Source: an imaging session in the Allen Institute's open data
# Faint gratings recruit the inhibitory cells of a running mouse's visual cortex, and strong, fast ones turn them down

Cortical inhibition is often pictured as a brake that presses harder as sensory input grows. In the upper layers of this mouse's primary visual cortex, most inhibitory neurons did the reverse. While the mouse ran, a grating of only 5% contrast held them active for as long as it lasted. A grating of 80% contrast, shown among fainter ones, excited them for only about a second. When that strong grating drifted quickly, 84% of the cells were suppressed, while a small minority were excited.

The animal's behaviour changed the picture again. On a grey screen, running swapped one set of active inhibitory cells for another. When the mouse stood still, strong gratings often threw the population into a shared rhythm near 5 Hz. All of this comes from one hour in one mouse.

## The circuit and the experiment

The inhibitory neurons of cortex fall into a few families. Parvalbumin (PV) cells inhibit the cell bodies of excitatory neurons, and somatostatin (SST) cells inhibit their dendrites. VIP cells mainly inhibit SST cells, which inhibit them in return. Neurogliaform cells, common in layer 1, spread slow inhibition widely. Because these families act on one another, a stimulus can lower an inhibitory cell's activity as readily as raise it.

This adult female mouse expressed the calcium indicator jGCaMP8s in inhibitory neurons of all families (Slc32a1-Cre). A two-photon microscope followed 466 cells in eight planes from 30 to 300 µm deep, roughly layers 1 to 3. Their families are unknown, so every cell-type name attached to a result below is a guess.

The mouse was head-fixed, free to run on a disc, and had no task. It saw 1,090 drifting gratings in eight directions, each lasting two seconds and followed by one second of grey. One 14-minute block varied contrast from 5 to 80% at a drift rate of 1 Hz. The next varied drift rate from 1 to 15 Hz at 80% contrast. After six minutes of grey screen, both blocks were repeated. Another thirty trials were blank.

The logged stimulus times ran 20 seconds early and are shifted here. The log also identified gratings only by number. Their contrasts and drift rates are inferred from the protocol and from the cells' responses, and their directions are less certain.

A "response" below is the change in fluorescence from just before a grating to its last second and a half, as a percentage of the cell's average brightness. Neuropil means the mesh of labelled axons and dendrites around each cell, whose glow contaminates the cell's own signal and can be subtracted only approximately.

## Most cells prefer faint gratings

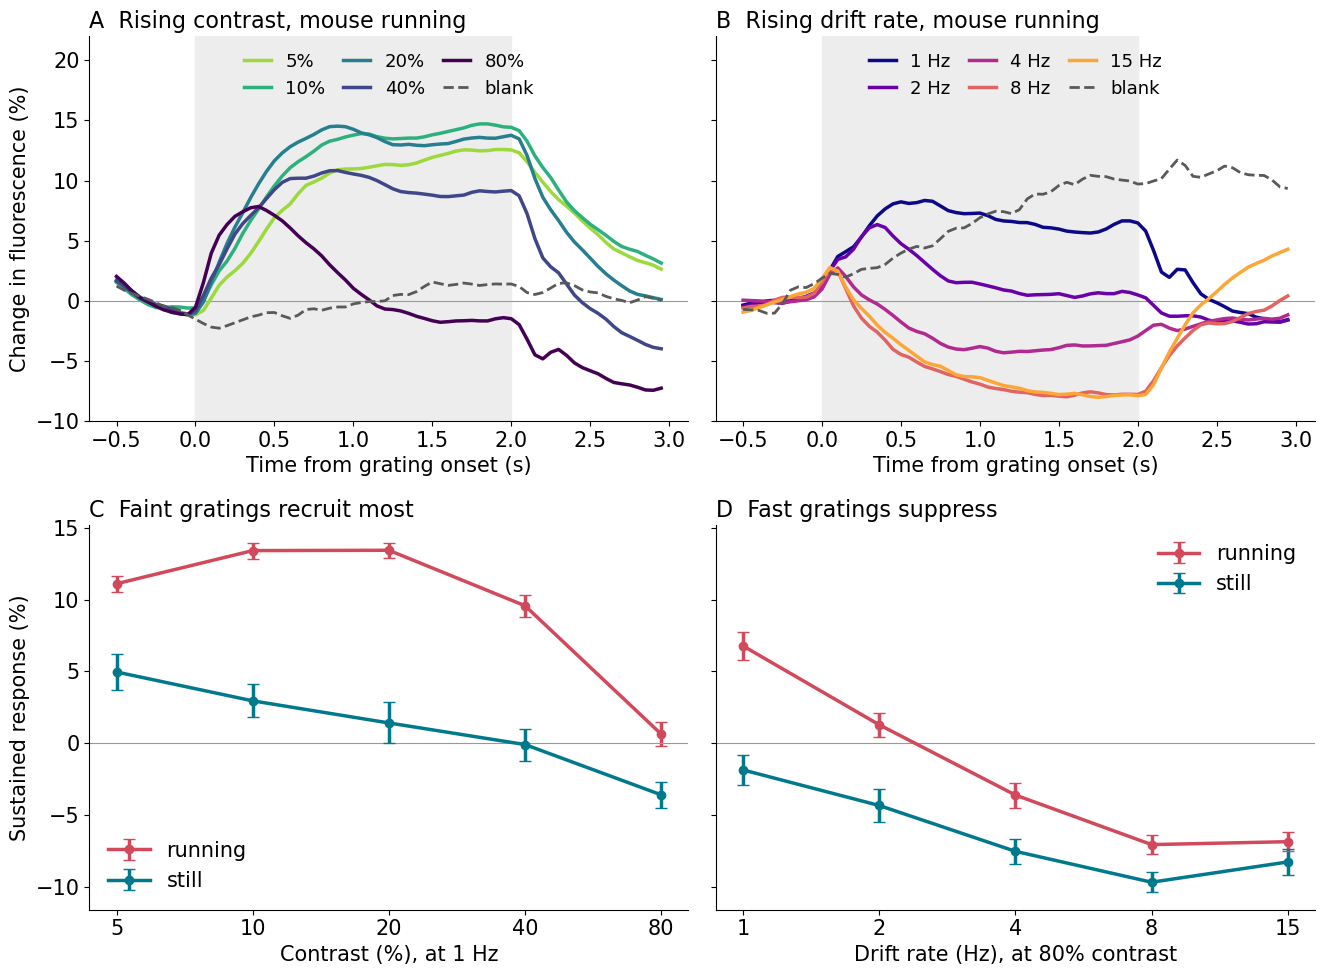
*Average of all cells. Shading marks the grating, and error bars are standard errors across trials.*

While the mouse ran, the population responded by 11% to a grating of 5% contrast and by 13% to contrasts of 10 and 20%. Its response fell to 10% at 40% contrast and to 0.6% at 80%. Blank trials in the same blocks gave 0.3%. Over all trials, 367 cells (79%) responded significantly more to 5–10% contrast than to 80%, and only 33 (7%) did the opposite.

In stillness the cells also favoured faint gratings, responding by 5% at the lowest contrast and falling by 4% at the highest. But faint gratings then lifted them no higher than their level on the long grey screen.

The preference held for about 84% of cells down to 242 µm, with no steady trend, and for 55% at 300 µm, although that drop nearly vanishes with no allowance for neuropil. With or without the allowance, the strongest grating drove the deepest cells more than those above. It raised them by 6.1% while lowering the shallowest by 4.5%.

The mouse itself reacted to gratings. If already running, it sped up by about 5 cm/s for faint ones but not for the strongest in those blocks. That does not explain the cells' preference, because on trials with steady speed faint gratings still gave 12% and the strongest 1%. The neuropil shared the preference, but so did 81% of the brightest quarter of cells, which are the least contaminated.

Other work offers a mechanism. With similar gratings, Millman and colleagues (2020) found that VIP cells respond at low contrast and are often suppressed at high contrast, where SST cells take over. The surprise here is how many cells behave that way, far more than VIP cells alone are likely to supply. One guess is that other families join in because they follow the surrounding excitatory cells, many of which also preferred low contrast in layer 2/3 in that study.

## Among faint gratings, a strong one wins the first moment and then loses

The preference for faint gratings takes time to appear. During running, the population reached half its peak in about 0.1 s at 80% contrast, against 0.5 s at 5%. Between 0.1 and 0.35 s, the strong grating gave the larger signal, 6.0% against 1.8%.

The order then reversed. The strong response peaked at 7.8% after 0.4 s and ended 1.6% below its starting level. Between the early and late parts of the strong grating, 73% of cells declined significantly. During the faintest grating 70% climbed, although slow build-up of calcium may contribute to that. In stillness the average showed no early peak.

The dip outlasted the stimulus. A faint grating that followed a strong one reached a level about 4–5 percentage points lower than one that followed another faint grating. The cells had started lower, and their rise was no smaller.

Recent history probably also explains why the same grating, 80% at 1 Hz, gave 0.6% in the contrast blocks but 6.8% in the drift-rate blocks during running. Among fast gratings the cells started from a depressed level and sagged much less. They settled at a similar absolute level in both settings.

The probable mechanism of the sag is fast excitation overtaken by a slower opposing process. That could be delayed inhibition from SST cells, or depression of the excitatory synapses that drive the population. The recording cannot separate the two.

## Fast gratings suppress the many and excite a few

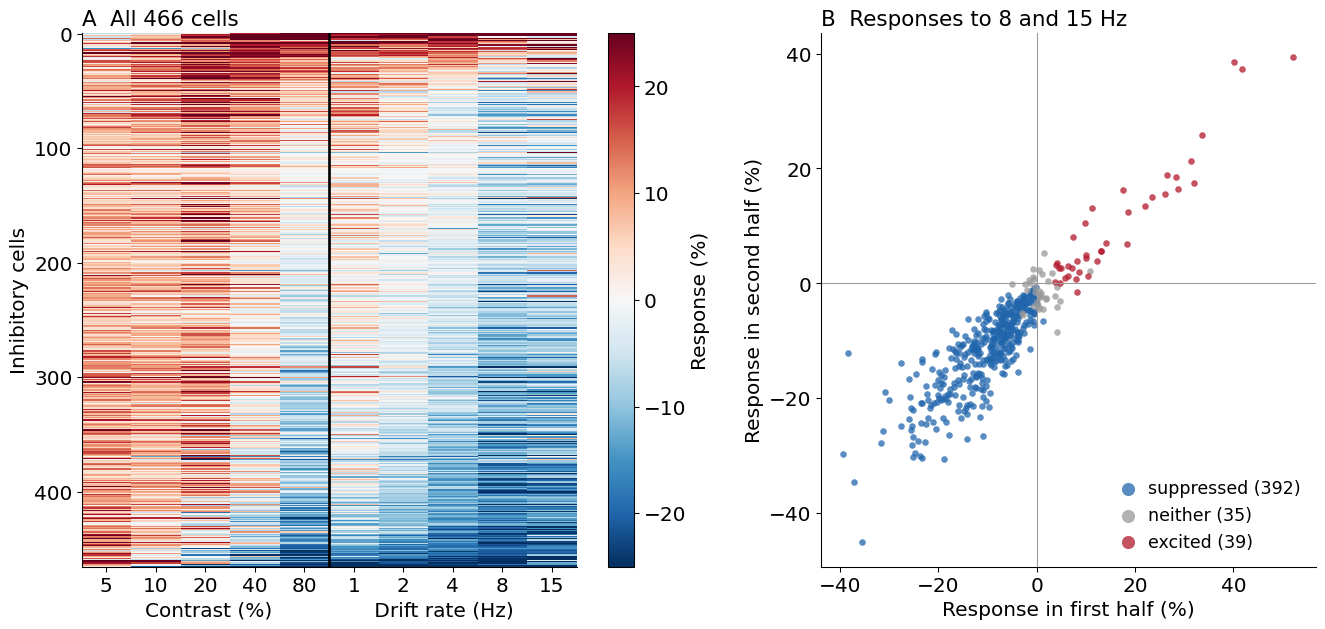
*Left: one row per cell, ordered on half of the trials and displayed for the other half. Right: one dot per cell, comparing the two drift-rate blocks.*

At high contrast, faster drift meant less inhibitory activity. The number of significantly suppressed cells grew from 98 at 1 Hz to 186 at 2 Hz and 319 at 4 Hz. Gratings at 8–15 Hz suppressed 392 cells (84%). The population fell by 8.2% on average, and it fell on 94% of these trials. Half the fall was complete by 0.6 s, and the cells regained their starting level about 0.6 s after the grating ended.

These gratings were not simply too fast to register. When a blank replaced a grating in the same blocks, the population rose by 7.7%, as if released. During fast gratings it sat about 19 percentage points below its level on the long grey screen. Suppression occurred during both running (6.9%) and stillness (9.0%). The mouse sped up about equally for fast and faint gratings, yet the cells moved in opposite directions.

Thirty-nine cells (8%) went against the crowd. They rose by 13% on average while the neuropil around them fell by 6%, and 25 of them preferred the fastest drift shown. Their number is uncertain, since only 12 rose significantly with no allowance for neuropil. They seemed commoner at 242–300 µm (13% of cells) than at 30–110 µm (4%), but that gradient depended on the same allowance.

Such widespread suppression differs from the findings of Bugeon and colleagues (2022). Their responsive PV and SST cells were almost all excited by gratings, although some VIP and Lamp5 cells (the latter include neurogliaform cells) were suppressed, as was the small Sncg family. Their gratings lasted half a second and drifted at 2 Hz. In this mouse, too, the first half second of a 2 Hz grating was mainly excitatory during running. Duration and speed may account for much of the difference.

One guess is that the excited few, perhaps SST or PV cells, inhibit the rest. Another is that fast gratings reduce local excitatory firing, so that most inhibitory cells lose their drive. Excitatory cells were not recorded, and less activity in inhibitory cells need not mean that their targets were released.

## Running changes which cells are active

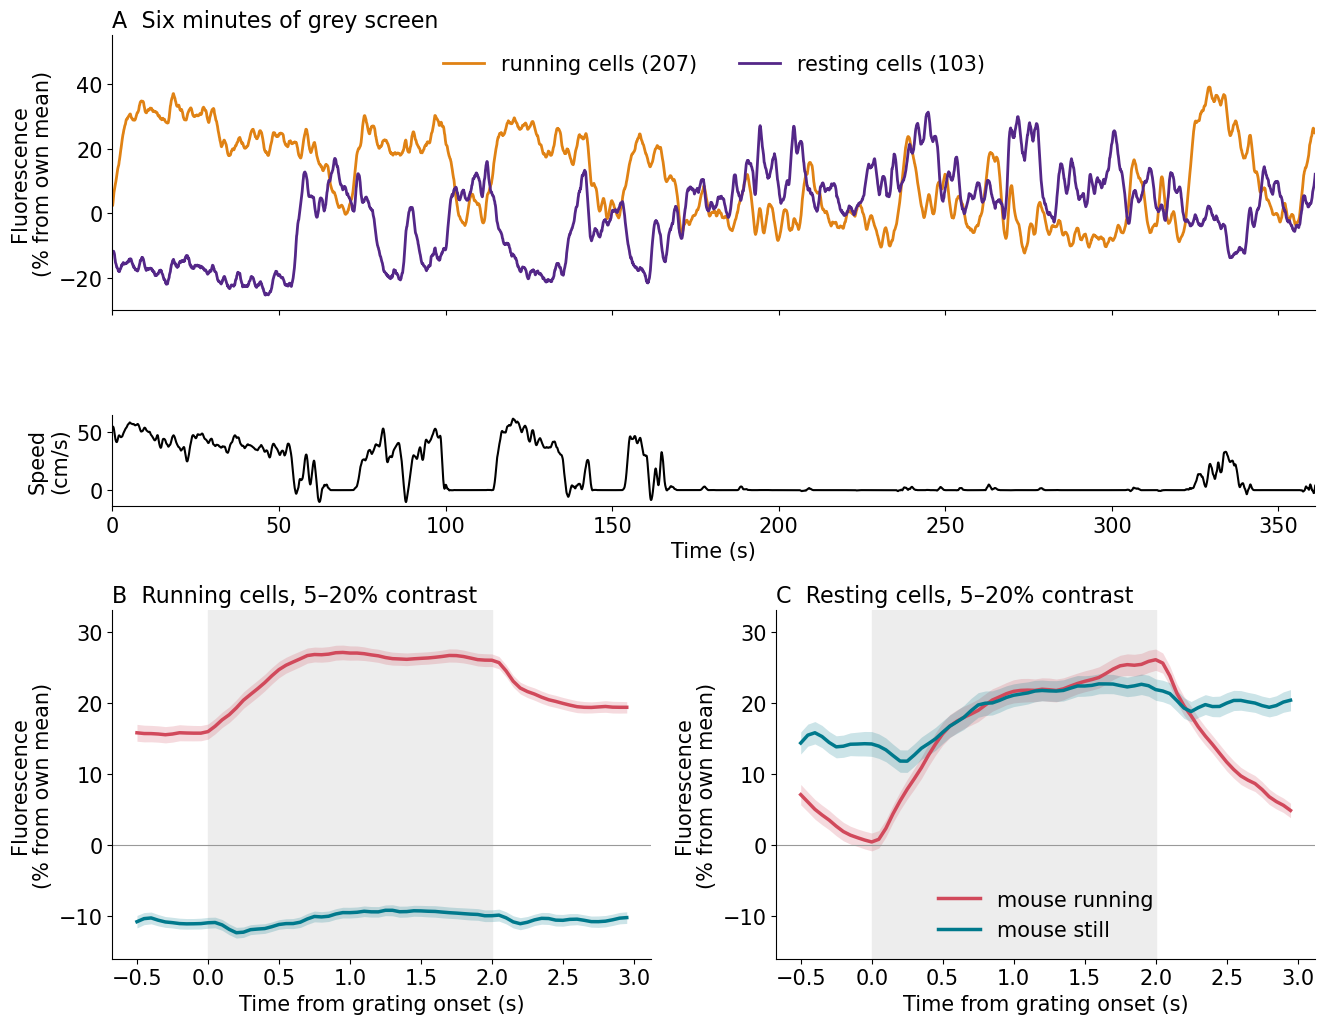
*Top: averages of two groups of cells defined by their behaviour on the grey screen, with running speed beneath. Bottom: the same groups during the later contrast block.*

On the grey screen, 207 cells (44%) were significantly more active during running, by 25 percentage points on average. Another 103 (22%) were more active during stillness, by 21 points. These "running cells" and "resting cells" traded places bout by bout, and both occurred at every depth. In the gaps between later gratings, 95% of running cells and 74% of resting cells kept their preference.

The groups treated faint gratings (5–20% contrast) differently in the later contrast block. Running cells responded by 10.7% when the mouse ran and by only 1.0% when it stood still. For them, running was almost a precondition for responding.

Resting cells gave the larger visual response during running, 18.6%, against 6.5% in stillness. Running held them about 11 points lower before each grating, and the grating then closed that gap in the group average, which ended 22% and 21% above the cells' mean brightness. Single cells still depended on state: about 40% ended significantly higher during running and 30% significantly lower. A cell that running turns down on a blank screen can therefore be highly active during running once there is something faint to see.

The resting label is not fixed. In the first block, when the mouse seldom stopped, these cells were on average more active during running. Movement of the brain is an unlikely source of the two groups, since they also differed in how they answered gratings within each state. Fast gratings suppressed both groups alike, about 86–87% of each.

Earlier studies found that VIP, Sncg and some Lamp5 cells tend to be more active during running, while many PV cells favour quiet, oscillatory states (Bugeon and colleagues, 2022). The effect of running also differs between darkness and visual stimulation, especially in SST cells (Pakan and colleagues, 2016). A plausible reading is that arousal signals excite the running cells, which hold the resting cells down until visual input frees some of them. Pupil size was unavailable, so running and arousal cannot be separated here.

## In the still mouse, gratings set off a 5 Hz rhythm

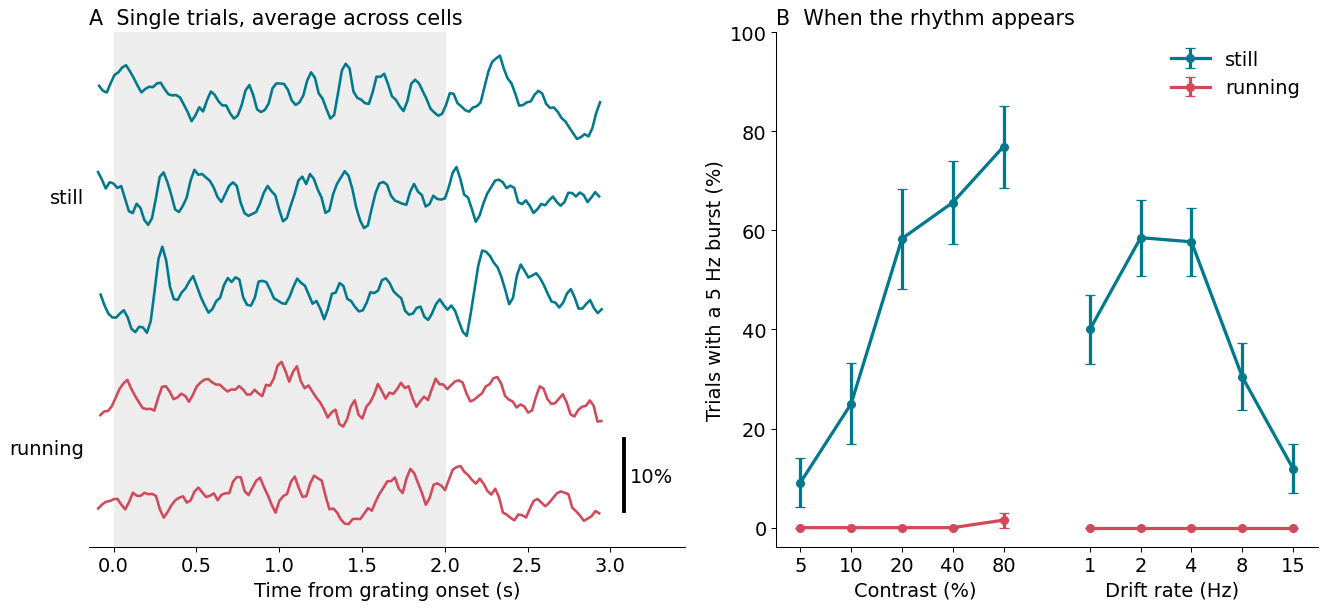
*Left: three clear bursts and two running trials, all at 40–80% contrast and 1 Hz, with slow changes removed. Right: how often a trial, including the grey second after the grating, contained a burst.*

When the mouse stood still, the inhibitory cells and their neuropil often pulsed together. The session held 171 bursts lasting at least half a second, with a median frequency of 4.7 Hz and a median duration of 0.9 s. About a fifth began just as a grating ended. The planes were scanned in turn, which makes a rhythm this fast visible across the population. The cells were not just following the passing bars, because they pulsed at about 4.5 Hz under gratings drifting at 1 Hz.

Bursts occurred on 158 of 374 still trials (42%) and on one of 563 running trials. They also depended on the stimulus. During stillness their probability rose from 9% at the lowest contrast to 77% at the highest. In the drift-rate blocks that same strong grating gave only 40%, rising to nearly 60% at 2–4 Hz and falling to 12% for the fastest drift. Bursts were all but absent in nearly three minutes of stillness on the grey screen. Contrast thus had opposite effects on two features of the population: it lowered sustained activity and made rhythmic activity more likely.

The rhythm engaged 330 cells (71%), and all but two peaked in the same half of the cycle. About 60% of cells still followed it with the neuropil fully subtracted. Tissue movement should brighten some cells while dimming others, and should be worst during running. The shared phase and the dependence on contrast point to a neural origin.

Visually evoked oscillations of 3–5 Hz are known in mouse visual cortex (Einstein and colleagues, 2017) and have been tied to the loop between cortex and thalamus (Nestvogel and McCormick, 2022). That loop is the likely source here, with inhibitory cells receiving its rhythmic drive. Familiar stimuli also promote 5 Hz oscillations, and earlier studies saw them in moving or aroused mice as well (Gao and colleagues, 2021). In this mouse, running almost abolished them, even late in the session after hundreds of gratings.

## The cells share a bias for certain directions

Four of the eight directions, alternating around the circle, drove the population better than the other four. If the directions were numbered in the usual order, these are the vertical and horizontal gratings. At drift rates up to 4 Hz they gave a response of 5.4%, against 1.7% for the obliques, although one oblique came close at 4%. The favoured four included the best direction of 77% of cells, where chance would give half.

The bias appeared in both halves of the session and during both running and stillness. It vanished at 8–15 Hz, where the two sets of directions suppressed the population equally.

Mouse visual cortex is known to over-represent vertical and horizontal edges (see Wiesbrock and colleagues, 2022). Inhibitory cells that pool many excitatory neighbours would inherit any bias those neighbours share, which is the probable explanation. The shape of the screen could also contribute. The preference for front-to-back motion that Millman and colleagues found in VIP cells was at most weak in this mixed population. At low contrast during running, presumed front-to-back motion and its opposite gave nearly equal responses, 14–15%, but the two obliques flanking front-to-back gave 14% against 10% for the other two.

## Over the hour the mouse ran less, and its cells kept their preferences

The population's response to faint gratings fell from 11.0% in the first contrast block to 7.9% in the second. This looks like habituation, but the mouse was running less: on 90%, 66%, 37% and 24% of trials in the four successive blocks. On running trials alone the response was 12.1% early and 14.1% late. Within the first block it sagged only slightly, from 12.7% to 11.2%. The level from which the cells started did shift. During running it was about 14 points higher in the second contrast block, through a slow change in either the brain or the imaging.

Individual cells kept their character. During running, their preference for faint over strong gratings correlated at 0.84 between blocks half an hour apart. Their responses to fast gratings correlated at 0.91. Of 367 cells suppressed by fast gratings in the first half, every one fell again in the second. These preferences probably reflect stable wiring, on which behavioural state acts from moment to moment.

Almost no cell was indifferent to the screen. In 460 of the 466, activity depended on which grating was shown, and in 438 this remained true after discounting everything shared with the nearby neuropil. The six exceptions had unusually noisy signals. Truly silent cells would be dim and easy to miss, so this describes the visible population only.

## What the session suggests

In this mouse, the sustained activity of upper-layer inhibitory cells was no gauge of stimulus strength. It was greatest when a running animal viewed something faint and slow, and least when the pattern was strong and fast. Strong input instead produced lasting activity in a minority of cells, an early volley during running and, at rest, a shared rhythm.

Calcium signals do not measure the inhibition that a target cell receives, and they may under-report fast-spiking PV cells. A few strongly driven neurons could deliver more inhibition than the many that fall quiet. A reasonable guess is that stronger stimuli hand inhibition from a broad population to a narrow one. The molecular identity of the few cells excited by fast gratings would be the most direct clue to whether that is so.

